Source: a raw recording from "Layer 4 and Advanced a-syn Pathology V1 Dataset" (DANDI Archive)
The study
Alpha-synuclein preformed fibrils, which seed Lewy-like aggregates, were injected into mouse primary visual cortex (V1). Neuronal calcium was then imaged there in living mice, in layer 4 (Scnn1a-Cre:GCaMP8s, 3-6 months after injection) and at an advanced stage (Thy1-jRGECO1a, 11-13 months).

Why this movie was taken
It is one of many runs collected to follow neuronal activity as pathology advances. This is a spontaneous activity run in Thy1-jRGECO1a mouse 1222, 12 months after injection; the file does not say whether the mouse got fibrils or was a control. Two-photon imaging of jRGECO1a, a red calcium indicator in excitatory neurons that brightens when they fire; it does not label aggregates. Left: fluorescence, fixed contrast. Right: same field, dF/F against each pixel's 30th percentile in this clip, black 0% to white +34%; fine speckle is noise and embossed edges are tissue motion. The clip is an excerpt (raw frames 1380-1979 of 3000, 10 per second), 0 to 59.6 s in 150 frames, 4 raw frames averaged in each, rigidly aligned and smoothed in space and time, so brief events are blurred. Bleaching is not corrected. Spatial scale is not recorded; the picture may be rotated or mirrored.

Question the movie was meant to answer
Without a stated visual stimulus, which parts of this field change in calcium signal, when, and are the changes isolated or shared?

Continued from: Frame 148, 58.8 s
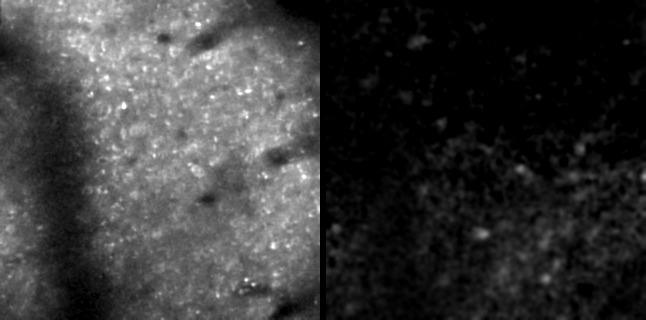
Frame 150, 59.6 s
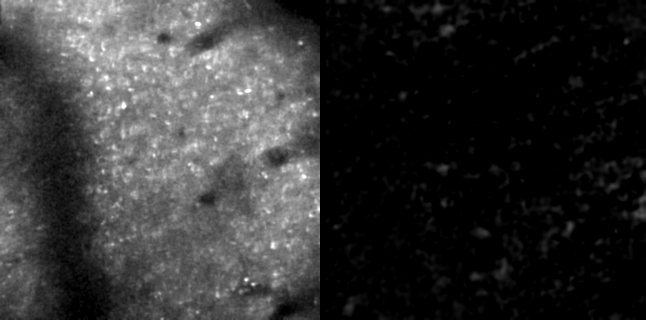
Excitatory neurons end the clip with their last clear event fading and few convincing new ones. The site between the dark band and the central gap keeps its strength through 59.2 s while the surrounding neuropil falls, then is only a faint smear by 59.6 s. That delay suggests a brief local burst followed by calcium clearance, though the deepening dip exaggerates the loss. The probable soma near the central gap had already lost its signal by 59.2 s and also dims in fluorescence; the remnant low in the field is gone too. Two short, weak patches beyond the gap persist, perhaps processes with residual calcium, but they are close to the noise.

The dip now reaches the side spared at 58.8 s. Fine detail weakens by about 2% as the field falls 3% below its mean, and a thin streak lies along the elongated gap, so movement and neuropil quieting cannot be separated here. Across the clip, isolated, rotating events in sites that often fire more than once are the firmest finding; shared rises recur, most convincingly near 30.8 s, and the neuropil swings with them mostly without a change of focus.

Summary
Excitatory V1 neurons admit calcium when they spike, which brightens jRGECO1a, and the signal fades as calcium is cleared. Over this minute, activity was mostly sparse and rotating: compact sites, probably somata or thick processes, rose to the top of the scale for about one to a few seconds while most neighbours stayed low (0.0, 11.6-12.8, 44.4-44.8, 51.2 and 57.6 s). Many fired more than once: the mid-field site at 20.8, 25.6 and 52.8 s, the one between the dark band and elongated gap at 1.6, 11.6-12.8 and 52.4-56.0 s, and the one low in the field at 53.6 and 58.0 s. The neuron by the elongated gap was active at 5.2 s and longest at 27.2-31.2 s. Shared rises of sites and neuropil came most strongly at 30.8 s, then at 35.6-36.0 and 23.2-23.6 s, and more weakly at 14.8, 43.6 and 55.2 s. The 30.8 s neurons dimmed at different times; the mid-field neuron peaked at 31.6 s and was faint by 32.4 s. The neuropil also dipped by about 4 to 6% below its mean (for example 10.4, 32.4, 47.2 and 50.0 s). Fixed fine detail kept its contrast in most dips, so shared neuropil quieting is likelier than movement. Nothing here separates diseased from healthy tissue.

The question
The movie largely answers this. Compact sites throughout the labelled tissue changed, mostly one or a few at a time. The isolated events are clear: 0.0 s, 11.6-12.8 s, 44.8 s, and 51.2 s. Shared changes also occur, most convincingly at 30.8 s, when 13 of about 90 sites were up together, more than independent timing predicts, and separated neurons far outgained the neuropil. Throughout the clip the number of active sites rises and falls with the neuropil (correlation 0.62), so its swings are probably largely neural. The dark band swings by a similar fraction because scattered or out-of-focus neuropil light reaches it; vessels carry such light in other V1 recordings, where neuropil fluctuations are also coherent over at least 200 micrometres [PMC5519560]. Focus or tilt remains a partial explanation for one-sided changes (38.8, 57.6 s), the 43.6 s rise and the 59.6 s dip. Coupling, cause and any effect of fibrils cannot be judged.

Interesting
Shared onset, separate endings. Neurons bright together at 30.8 s faded at different times through 32.4 s. Common input may recruit cells while intrinsic properties or local inhibition set duration. Confidence is moderate for the timing, low for the cause. Repeated events, faster volumetric imaging and targeted electrical recording would test it.

Adjacent bodies, separate events. Abutting sites beside the dark band were strongest at different times, one at 44.4-44.8 s and the other at 37.2 and 51.2 s. Neighbours may receive different inputs, or the first site may be a dendrite of another cell. Confidence is high that the sites differ, low that both are somata. A structural stack and longer pairwise correlations would help.

A peak followed by a trough. The largest neuropil rise (30.8 s) gave way within 1.6 s to one of its deepest dips (32.4 s) with fine detail unchanged. Recruited inhibition or a passing arousal state could quiet the network after shared firing; arousal depolarises and then hyperpolarises V1 in other work [PMC5883328]. In a grating run of the same mouse the neuropil swings by a similar amount about every 4 s, which suggests that such swings can be neural, though stimulus times are not stored. Confidence is moderate that the swing is neural, low for the cause. Pupil and locomotion tracking, with a calcium-insensitive fluorophore, would test it.

